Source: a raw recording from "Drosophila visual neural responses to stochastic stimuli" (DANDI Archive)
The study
The authors alter ion channel expression in single cell types of the fruit fly motion-detection circuit and ask how the timing of excitatory and inhibitory inputs relates to the speed tuning of motion detection. The direction-selective T4 cells (light edges) receive excitation from Mi1 and Tm3 and inhibition from Mi4 and CT1.

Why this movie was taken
It is one of many recordings collected to measure responses of individual cell types with and without channel manipulations. Here Tm3 overexpresses the potassium channel slowpoke. Two-photon imaging (930 nm) of Tm3 in the optic lobe of a living female fly; GCaMP6f brightens as calcium rises. One fluorescence panel, greyscale, fixed contrast. The 59.69 s clip (195 frames) comes from raw frames 10137-10916 of 11577, four averaged per frame (about 0.31 s each, assuming the stated 13 Hz; the series header says 3 Hz, taken to be an error), so faster changes are blurred. Frames appear already motion-corrected, possibly leaving black margins and jumps; bleaching is not corrected. Visual stimuli were used in the session, but what was shown during this clip is not stored. Stripes or uniform flicker are probably stray stimulus light. No scale; orientation uncertain; no structures labelled.

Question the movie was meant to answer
How does calcium in Tm3 neurons vary over time during a visual stimulation session when slowpoke is overexpressed in them?

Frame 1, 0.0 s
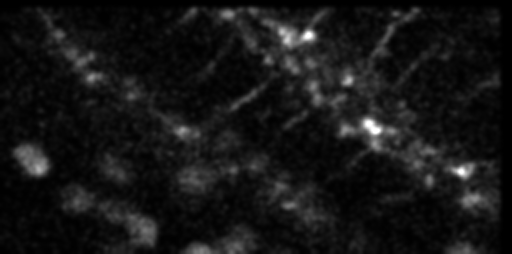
The system is a set of Tm3 neurons, one of the columnar cell types that carry brightness information through the fly's optic lobe. In other work, Tm3 gets much of its input from L1, whose glutamate inhibits it; light hyperpolarizes L1, so Tm3 is released and depolarizes to brightening. Voltage-gated calcium entry then drives acetylcholine release onto T4 dendrites in the deep medulla. Slowpoke is a BK potassium channel opened jointly by depolarization and calcium, so extra copies should hasten repolarization and perhaps shorten or shrink calcium responses, though compensation could obscure this.

Here Tm3 arbors form a beaded diagonal band, probably a medulla layer where neurites of many columns branch and make synapses. Thin, roughly parallel neurites cross toward it, as expected of fibres linking layers within columns, and a sparser beaded strand lies apart from it. The rounded, more even profiles on the far side of that strand may be cell bodies, though out-of-plane terminals are possible.

GCaMP6f is brightest in a few varicosities of the band, while the connecting neurites are dim. One frame cannot separate high calcium from more indicator or a thicker swelling, so whether these sites are active must await changes over time.

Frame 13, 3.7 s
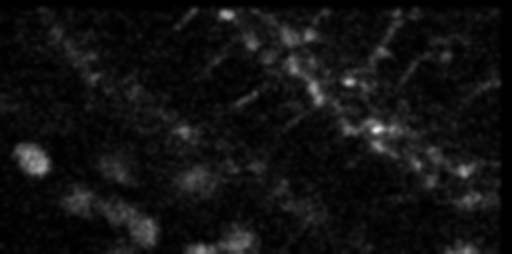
Tm3 calcium rises and falls repeatedly across many columns at once, probably following the visual stimulus. Stray stimulus light in cell-free areas flickers until about 2.2 s and is then steady. While it flickers, GCaMP6f dims by 0.6 s, rebounds in the main band and the separate strand by 1.2 s, dims again by 2.2 s and recovers at 2.5 s; once the light is steady, GCaMP6f declines through 3.7 s. The brightest varicosities therefore carry changing calcium, not just more indicator. The stray light itself varies far less than the arbors, so it cannot account for their signal.

Such synchrony suggests shared drive, probably changing light relayed through L1, although the stimulus pattern is unknown. Each rise would reflect depolarization opening calcium channels; falls within about 0.6 s fit channel closure, calcium clearance and GCaMP6f's own decay. Slowpoke may speed repolarization, but without control cells its effect cannot be judged. The rounded profiles brighten slowly, by at most about a fifth, and skip the fast swings, which suits cell bodies with smaller, slower calcium changes.

By 3.7 s the separate strand has nearly faded while a chain of mid-band swellings persists, so activity may differ by site, or the tissue may have shifted slightly in depth.

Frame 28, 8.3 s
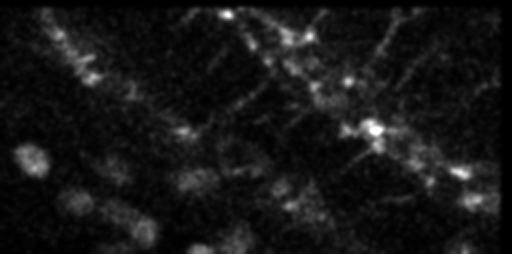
Tm3 neurons pass through a weak-activity phase, then load calcium together across columns and in both arbor layers. GCaMP6f falls through 5.2 s, rebounds modestly at 6.2 s and is still low at 7.4 s. By 8.3 s it has risen steeply in the main band, the separate strand and the beaded patch that continues this strand past the cell bodies. Full recovery rules out bleaching as the cause of the dimming.

Stray stimulus light stays steady through most of the weak phase, dips at 7.4 s and brightens sharply at 8.0 s, just as the arbors load. A brightening that releases Tm3 from L1 inhibition, with calcium channels then opening at both levels, is therefore the likeliest cause. Because the strand lies nearest the somata, it may be a distal medulla layer, with the main band deeper. The somata sink by roughly a quarter during the weak phase and start to recover by 8.3 s, so they share the rhythm with a smaller swing.

The strand's return shows its earlier fading was reversible. The mid-band chain gains less than its neighbours, so columns may differ, though some neurites change visible length, suggesting slight depth drift. Even with extra slowpoke, Tm3 can still mount strong calcium rises.

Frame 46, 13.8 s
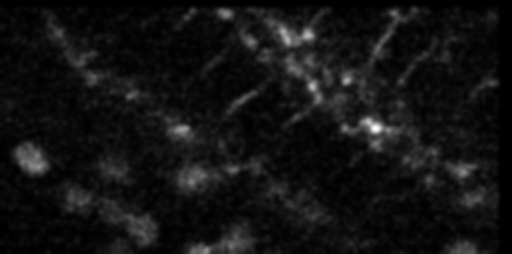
Tm3 calcium stays high for about another 1.5 s, dips, reloads and then unloads. GCaMP6f holds through 9.8 s, drops in both arbor layers by 10.2 s, peaks again in both at 11.4 s and declines through 13.8 s. Stray stimulus light is mostly dim from 9.8 to 10.8 s, bright at 11.4 s, and steady from about 12.6 s, so the dip fits a darker moment and the final decline the end of the flicker. Sustained or repeated depolarization would renew calcium entry until that drive stops. Extra slowpoke evidently does not restrict every calcium elevation to a brief pulse.

The last decline is uneven: the beaded patch and the varicosities at the band's far end dim first, while the large central varicosity, the mid-band chain and one swelling on the strand stay bright. Slower calcium clearance or lingering drive at those sites could produce this, as could patterned light reaching columns at different times. Some interlayer neurites become clearer as one below the central varicosity fades, so a slight depth shift may contribute. The somata peak late, near 12.3 s, and then fall, as expected of compartments that follow arbor calcium slowly.

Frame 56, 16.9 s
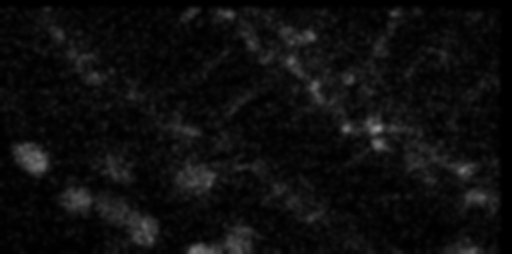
Tm3 neurons spend these three seconds returning to a low-calcium state across columns and in both arbor layers. GCaMP6f drops most steeply by 14.8 s, then hovers, with at most a slight rise in the mid-band chain at 16.0-16.3 s, and is weakest at 16.9 s. Stray stimulus light remains steady throughout, so this low state is probably Tm3's level under constant light rather than a response to darkening. The somata fall too, but by about a fifth, against about half in the central varicosity, so dimmer excitation is unlikely to explain the loss.

GCaMP6f itself usually decays within a few hundred milliseconds, so the slow tail probably means that excitatory drive faded gradually after the flicker, leaving some residual calcium entry. Acetylcholine release onto T4 would be expected to fall too. BK channels need depolarization and calcium, so the extra slowpoke should matter less now than during the peaks.

The large central varicosity loses its lead while the swelling just below it stays visible and becomes relatively prominent. That could be a local calcium difference, but a slight depth shift remains plausible.

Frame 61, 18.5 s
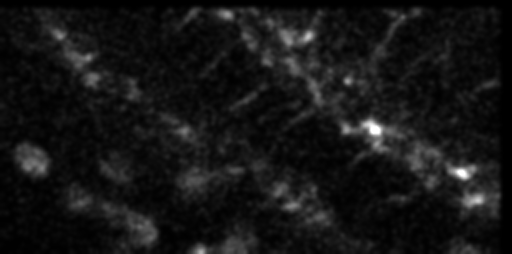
Tm3 neurons leave the low-calcium state and reload together across columns as stray stimulus light begins to vary again. GCaMP6f is still low at 17.2 s, jumps in both arbor layers by 17.5 s, then climbs further in the main band, with a second step by 18.5 s. The light brightens at 17.2 s, one sample before the first jump, so brightening has probably released Tm3 and reopened calcium channels, with repeated or sustained drive building calcium faster than it is cleared.

The layers do not follow one time course: the strand's end farthest from the beaded patch leaps at 17.5 s, eases by 18.2 s and regains its level by 18.5 s, while the patch, the central varicosity and the band's far-end varicosities gain more steadily. Local calcium handling, or columns viewing different light, could explain this.

The somata lag: they are near their lowest at 17.2 s and have begun to rise by 18.5 s. The swelling below the central varicosity had already lost prominence at 17.2 s, before the rise, which favours the earlier depth-shift reading. Strong reloading again shows that extra slowpoke does not prevent large calcium rises.

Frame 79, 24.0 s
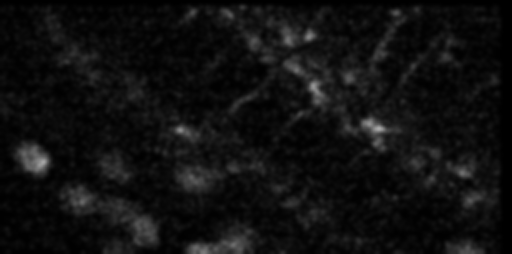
Tm3 neurons hold calcium high for several seconds, with one main dip, and then unload together. GCaMP6f eases in the main band and the beaded patch by 20.3 s, is lowest near 20.9 s, recovers by 21.2-22.5 s, and collapses in the band between 23.1 and 24.0 s. Such a plateau needs renewed calcium entry, because the indicator alone would decay far sooner; repeated depolarizations blurred together are as plausible as one sustained response. Stray stimulus light stops fluctuating at about 22.6 s, just before the collapse, so the drop probably marks withdrawal of visual drive, with channel closure and clearance then dominating. Extra slowpoke may hasten this, but the clip cannot test it.

The unloading is staggered: the strand, patch and far-end varicosities are already dimmer at 23.1 s, while the mid-band chain brightens and the central varicosity stays high. As at 13.8 s, the chain outlasts its neighbours just after the flicker ends, so slower clearance or lingering drive there is plausible; a long interlayer neurite again becomes clearer, so a recurring depth shift could also contribute. The somata rise during the plateau and fall after it, more slowly than the arbors.

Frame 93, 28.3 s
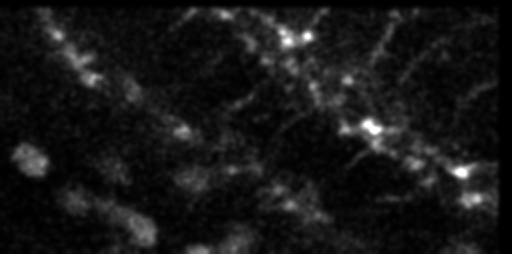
Tm3 neurons rest at low calcium for about three seconds, then reload together across columns and in both layers. GCaMP6f makes only a small rise at 24.6 s, sinks to its weakest at 26.8 s, begins to rise at 27.1 s, then climbs steeply by 27.7 s and further by 28.3 s. Stray stimulus light is steady through the rest, dips at 27.4 s and returns by 27.7 s. Strong reloads have now begun near 8, 17.5 and 27.5 s, each with renewed light changes, so a repeating stimulus of roughly 10 s is more likely than irregular spontaneous activity. Each onset probably reflects renewed depolarization reopening calcium channels.

The central and far-end varicosities are about halfway up at 27.7 s, whereas the paired varicosities beyond the mid-band chain have gained less and catch up by 28.3 s; columns stimulated at different times could explain so small a lag. The chain barely gains, as at 8.3 s, having outlasted its neighbours during declines. It may therefore follow a slower time course, although recurring depth shifts remain possible. The somata also rise by 28.3 s, so they share the load with smaller swings.

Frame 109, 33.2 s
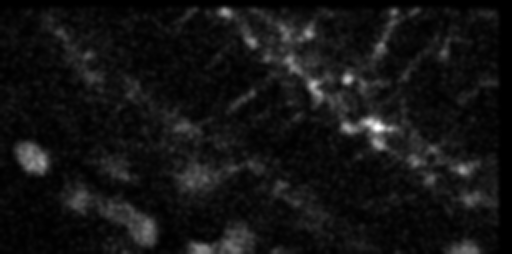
Tm3 neurons load and unload calcium together about every second to 1.3 seconds, rather than holding one plateau. GCaMP6f peaks at 28.9, 29.8, 31.1 and 32.3 s in both arbor layers, with dips at 29.2, 30.8 and 32.0 s. Stray stimulus light keeps fluctuating until about 32.3 s: it is dim at 31.4-31.7 s, just before the last dip, and bright at 32.0 s, just before the last peak. Each rise probably reflects shared depolarization opening calcium channels, and each fall, channel closure and clearance. Four reloads within four seconds show that extra slowpoke still permits rapid, repeated rises, though whether it shortens them cannot be judged here.

These quick swings sit within one high-calcium phase, so they are compatible with the slower 10 s rhythm: fluctuating light could alternate with rest.

The mid-band chain rises with its neighbours at these peaks, so it probably shares their drive. By 33.2 s, with the light steady, the strand, patch, paired and far-end varicosities fade while the chain persists. This repeats the order seen after earlier loads, which suits slower unloading at the chain; the neurite below the central varicosity vanishes too, so a depth shift may contribute. The somata change slowly and do not follow the fast swings.

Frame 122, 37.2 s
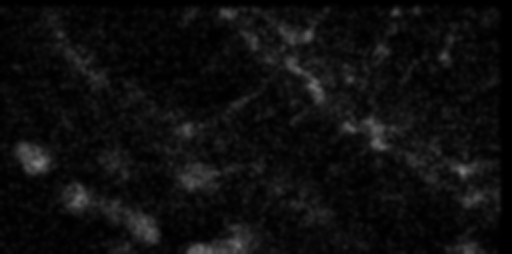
Tm3 neurons leave the rapid cycling and settle at low calcium, with only a weak partial reload. GCaMP6f falls across the main band within 0.6 s of 33.2 s, recovers modestly at 35.1-36.0 s in the band and the separate strand, then sinks again by 37.2 s. Stray stimulus light is steady throughout, so the low state again goes with unchanging light. The somata fall too, but more slowly and by about a third, against two thirds in the central varicosity. The first drop is quick enough for channel closure and clearance, with GCaMP6f's own decay setting part of its speed. Under steady light the small reload is not obviously stimulus-driven; weak residual or spontaneous drive could produce it. Renewed L1 inhibition, which other work attributes partly to the glutamate-gated chloride channel GluClα (PMC6845231), could hold Tm3 down, but extra slowpoke might also blunt responses.

The mid-band chain drops with its neighbours at 33.8 s, further evidence that it shares their drive. The swelling below the central varicosity is relatively prominent by 36.0 s and then outlasts it, while an interlayer neurite lengthens into view, so a depth shift may contribute again.

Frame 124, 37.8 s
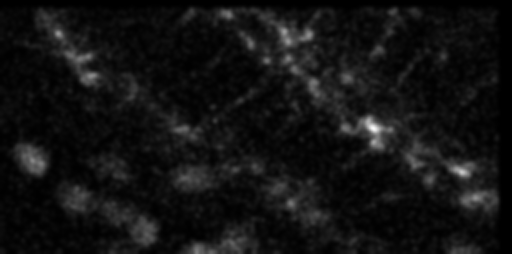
Tm3 neurons leave the low-calcium state abruptly and reload together across columns. At 37.5 s, as stray stimulus light dips and begins to fluctuate again, GCaMP6f gains only slightly, mostly in the central varicosity and the separate strand. By 37.8 s it has jumped there and in the beaded patch and far-end varicosities. Much of the rise therefore falls within about one sample, as expected if shared depolarization opens calcium channels faster than clearance and extra slowpoke's potassium current can oppose it. Release onto T4 would probably rise too.

The mid-band chain barely changes, although it matched its neighbours at 29.8 and 32.3 s. A slow start there has accompanied other loads, so the chain may fill later than its neighbours, though tissue movement could mask part of its response. Local amplitudes are less reliable than the shared timing. The somata have gained only slightly by 37.8 s, so the change is mainly in the arbors, and movement alone would less easily brighten so many sites in both layers.

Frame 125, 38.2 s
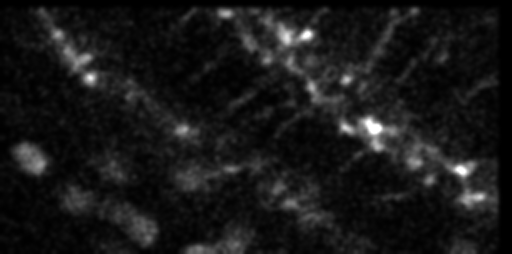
Tm3 neurons keep loading calcium after the abrupt onset, in both layers and most strongly in the main band. GCaMP6f climbs by about half in the central varicosity, the far-end varicosities and the strand, and by less in the beaded patch. The somata also begin to brighten, far less than the main gains in the band, so calcium may be starting to rise there too. Calcium entry is probably still outpacing clearance, although GCaMP6f's own rise time and the averaging could stretch a briefer influx. Extra slowpoke has not ended the rise within this sample.

The paired varicosities complete most of their rise only now, whereas the central varicosity was already more than halfway up at 37.8 s. A similar small lag appeared at the 27.7-28.3 s load, so these columns may be driven at slightly different times, although the difference is close to one sample.

Several thin interlayer neurites brighten together, and the mid-band chain now gains signal as well. Because they follow the arbors in the same direction, calcium is probably rising along the neurites too, though steadier tissue may sharpen them.

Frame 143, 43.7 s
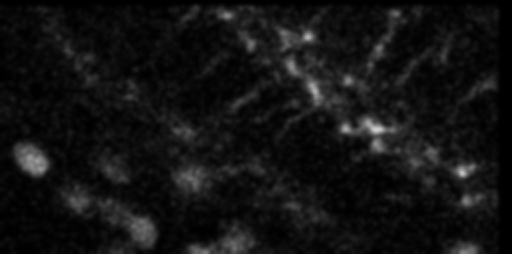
Tm3 neurons sustain about five more seconds of high but fluctuating calcium, then unload together. GCaMP6f dips in both arbor layers at 39.1-39.4 and 41.8 s, recovers between and again by 42.8 s, then collapses by 43.7 s. Stray stimulus light fluctuates until about 42.5 s and is then steady, so repeated light-driven depolarizations probably renew calcium entry until the flicker stops, leaving channel closure and clearance to dominate. Extra slowpoke neither prevents the reloads nor visibly shrinks them progressively. The somata climb slowly, peak near 41.2 s and fall only partly by 43.7 s, so dimmer excitation cannot explain the loss.

Loads near 8, 17.5, 27.5 and 37.8 s and unloads near 14, 24, 33.5 and 43.7 s form a slow cycle of about 10 s, with faster fluctuations on top. Roughly 5 s of flicker alternating with 5 s of steady light would produce this.

The beaded patch fades by 42.8 s, while the main band is still loaded. The mid-band chain peaks as the flicker ends and again outlasts its neighbours. This order has followed each earlier load, so slower unloading along the chain is plausible, though a depth shift tied to the cycle could mimic it.

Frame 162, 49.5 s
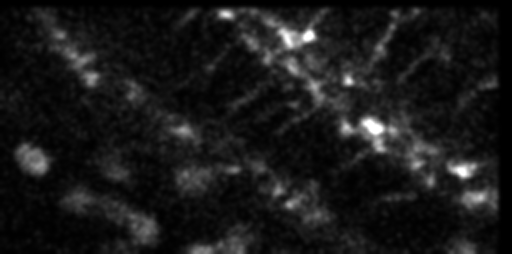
Tm3 neurons rest at low calcium for about three seconds under steady light, then reload in steps as stray stimulus light begins to fluctuate. GCaMP6f sinks to its weakest at 46.8 s, apart from a faint gain in the separate strand at 45.5 s, rises in both arbor layers by 47.7 s, slips back at 48.3 s after the light dims, and climbs again to 49.5 s. This onset, about 10 s after the last, strengthens the slow-cycle reading and a repeating stimulus.

At 47.7 s the strand has covered more than half of its rise, whereas the paired, central and far-end varicosities surge mainly between 48.6 and 49.5 s. A lag this long cannot be voltage spreading along one neuron. More likely, moderate drive goes further toward filling the distal response, while stronger or repeated depolarization adds calcium entry in the main band. Even late in the clip, extra slowpoke has not prevented a large rise.

The somata lag the arbors and rise only modestly by 49.5 s. The mid-band chain gains with its neighbours by 49.5 s, arguing against opposite calcium there.

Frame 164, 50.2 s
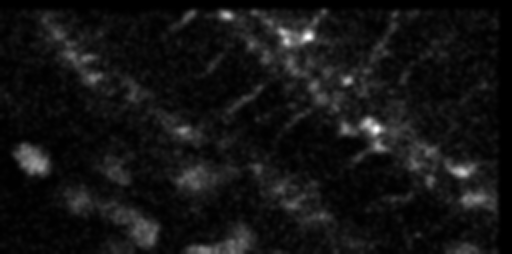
Tm3 neurons begin to unload calcium across columns and in both layers, within about 0.6 s of the latest surge. GCaMP6f falls by 49.8 s in the beaded patch, the central varicosity and the far-end varicosities, and falls further by 50.2 s. Somata hold or brighten slightly, so dimmer excitation is unlikely. Shared depolarization has probably weakened, letting channel closure and clearance outpace entry. Extra slowpoke could speed repolarization, but GCaMP6f's own decay and the averaging limit what this fall can reveal.

The central and paired varicosities stay well above their 46.8 s level, so this is a partial unloading. It resembles the earlier dips within high-calcium phases, though it could also begin a longer decline.

The mid-band chain holds at 49.8 s, then drops by 50.2 s, so it lags its neighbours but still follows the same direction. Some interlayer neurites sharpen while others fade, and the swelling below the central varicosity persists, so a depth shift probably exaggerates these local differences.

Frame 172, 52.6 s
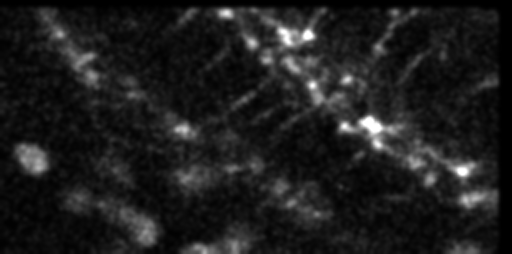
Tm3 neurons remain in the high-calcium phase, reloading twice with a deep dip between. The drop at 50.2 s was therefore an internal dip, not the start of the longer decline I allowed for. GCaMP6f rebounds in both layers by 50.5 s, stays fairly high through 51.7 s, falls by 52.0-52.3 s, then jumps within one sample at 52.6 s. Stray stimulus light brightens across the whole field at that same sample, above anything earlier in the clip, but adds only a few percent of the jump in the central varicosity. A large brightening has therefore probably released Tm3 strongly and opened calcium channels together. The extra slowpoke, if it does hasten repolarization, still leaves the cells able to reload quickly.

At 52.6 s the mid-band chain, central, paired and far-end varicosities rise together, with no visible lag, so their earlier stagger is not fixed. The strand rises almost as steeply in proportion, to its brightest level so far, while the patch gains less. The chain more than doubles, so a strong brightening drives it fully. The somata rise slowly across these seconds, as in earlier high phases. The neurite below the central varicosity shrinks to a fragment, so a small depth shift may contribute.

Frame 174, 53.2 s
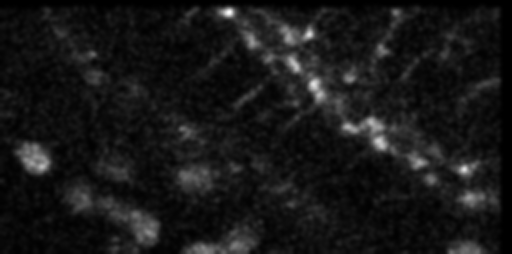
Tm3 neurons unload calcium again within about 0.6 s of the latest jump, across columns and in both layers, although stray stimulus light stays bright. GCaMP6f in the separate strand and beaded patch is already dimmer at 52.9 s and nearly gone by 53.2 s, while the central, paired and far-end varicosities lose most of their signal in the second step. The fall is therefore not a response to darkening: Tm3 seems to signal the brightening itself and then adapt. In other work, Tm3 calcium also responds transiently to light flashes (PMC6845231). Drive has probably waned despite the light, leaving channel closure and clearance to dominate. The timing, about 10 s after the unload at 43.7 s, suits the end of a high phase.

This fall is nearly as quick as the preceding jump. The strand's earlier loss could mean faster clearance or earlier adaptation there.

The mid-band chain and the swelling below the central varicosity persist, so these sites may hold calcium longer under bright light; the neurite fragment beside that swelling fades, so a depth shift could exaggerate the contrast. Whether slowpoke hastens the fall remains untestable here.

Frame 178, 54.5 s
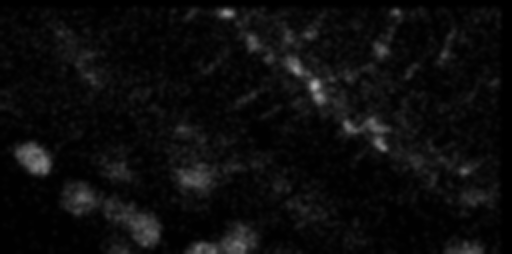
Tm3 neurons keep unloading under steady bright light, and the stimulus light then goes out. GCaMP6f drops across the main band by 53.5 s, falls more gently through 53.8 s, and shows no clear rebound through 54.5 s, whereas the dip at 50.2 s recovered within one sample. Stray stimulus light, bright and steady since 52.6 s, falls abruptly at 54.5 s to well below any earlier level, so most of the unloading precedes darkness and reflects adaptation to the brightening. Fast-then-slow decay fits waning drive and channel closure, followed by clearance of residual calcium; release onto T4 probably falls too. Extra slowpoke should contribute less as cells repolarize. The somata lose about a quarter of their signal, far less than the arbors.

The mid-band chain dims with the rest but holds near 45, above its level in earlier low phases near 30, as the varicosities toward the band's ends nearly disappear. Calcium along this strand-facing edge of the band may therefore be sustained by steady light, while neighbouring sites signal mainly the change. Thin neurites appear and vanish between samples, so small depth shifts still distort local comparisons.

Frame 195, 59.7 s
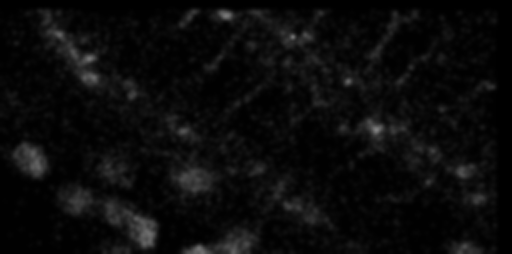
Tm3 neurons spend the end of the clip in probable darkness, at low calcium with one weak partial reload. Stray stimulus light stays about two thirds below its earlier steady level, without flicker, so the 10 s cycle has ended with the stimulus, which explains why no load follows near 57.5 s. GCaMP6f in the central and far-end varicosities and the mid-band chain falls below earlier low phases, as expected if darkness lets L1 inhibit Tm3, while the strand and paired varicosities settle near their former resting levels.

A weak reload still occurs: GCaMP6f rises by 56.3 s in the separate strand, the beaded patch and the paired varicosities, and eases by 57.8 s. The central and far-end varicosities then gain slightly by 58.5-59.1 s. With no light change to cause it, spontaneous or recurrent input is a guess. Bleaching is unlikely to explain the low state, since arbors loaded strongly at 52.6 s.

The chain fades within about 0.6 s of the light going out and stays absent. Somata keep their shape and position, so loss of light-sustained calcium is at least as likely as a lasting depth shift, which could still hide some activity.

Overall, slowpoke-overexpressing Tm3 still mounts repeated, large calcium rises, but slowpoke's effect on them needs control cells.

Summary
Tm3 neurons carry brightness signals across optic-lobe columns. In other work, light hyperpolarizes L1, which relieves Tm3 of glutamatergic inhibition; Tm3 then depolarizes, calcium channels open and acetylcholine is released onto T4. Here GCaMP6f rises and falls together across many columns and in two arbor layers, the main band and the separate strand. The putative somata follow with smaller, slower swings. Shared visual drive is the likeliest cause, because stray stimulus light in cell-free areas changes on the same schedule.

That light fluctuates for about 5 s and is steady for about 5 s, five times over. Calcium loads near 8, 17.5, 27.5, 37.8 and 47.7-49.5 s, as fluctuation begins, and unloads near 14, 24, 33.5 and 43.7 s, after it stops. High phases contain faster dips and reloads, with peaks at 28.9, 29.8, 31.1 and 32.3 s, so calcium entry is repeatedly renewed. At 52.6 s the light brightens and Tm3 jumps, then unloads within a second although the light stays bright until 54.2 s. From 54.5 s the stimulus light is off and the cycle ends; calcium stays low apart from a weak reload near 56.3 s. Small depth shifts may distort local amplitudes.

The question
Largely, for this fly. With slowpoke overexpressed, Tm3 calcium is not silent or steady. It alternates between low phases under steady light and high, fluctuating phases under changing light, largely in step across columns. Low frames at 16.9, 37.2, 46.8 and 54.5 s contrast with loaded frames at 8.3, 18.5, 38.2, 49.5 and 52.6 s. Onsets can occur within about one sample (37.5-37.8 s), and the strong late rise at 52.6 s argues against bleaching as the main cause of dimming. Two other slowpoke flies of this dataset also carry more arbor calcium in the corresponding part of a 10 s cycle, which supports a shared stimulus schedule. The movie cannot show whether slowpoke shortens, shrinks or speeds responses: there are no unmanipulated control cells or voltage signal, and averaging and GCaMP6f kinetics blur fast changes. The stimulus schedule is inferred from stray light, and its spatial pattern is unknown.

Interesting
First, Tm3 unloads at 52.9-53.5 s while the light stays bright, so it signals the brightening more than the brightness. Transient flash responses are known for Tm3 (PMC6845231). Confidence is moderate. Comparing long light steps in slowpoke and control flies would show whether the extra channel hastens this decay.

Second, the mid-band chain behaves unlike its neighbours. It peaks as each fluctuating period ends, outlasts the strand and far-end varicosities, holds an intermediate level under bright light and vanishes when the light goes out. Calcium on this edge of the band may be sustained by light or cleared slowly. Confidence is moderate to low, because a depth shift locked to the stimulus could mimic it, although the somata keep their shape and position. Volumetric imaging with a calcium-insensitive reference during light steps would test this.

Third, the layers fill differently at 47.7 s, when the strand has covered more than half of its rise and the main band less, but at 52.6 s both surge. The paired varicosities also lag the central one slightly at 27.7-28.3 and 37.8-38.2 s, but not at 52.6 s. Graded drive or patterned light could explain this. Confidence is low. Receptive-field mapping and faster imaging would test it.

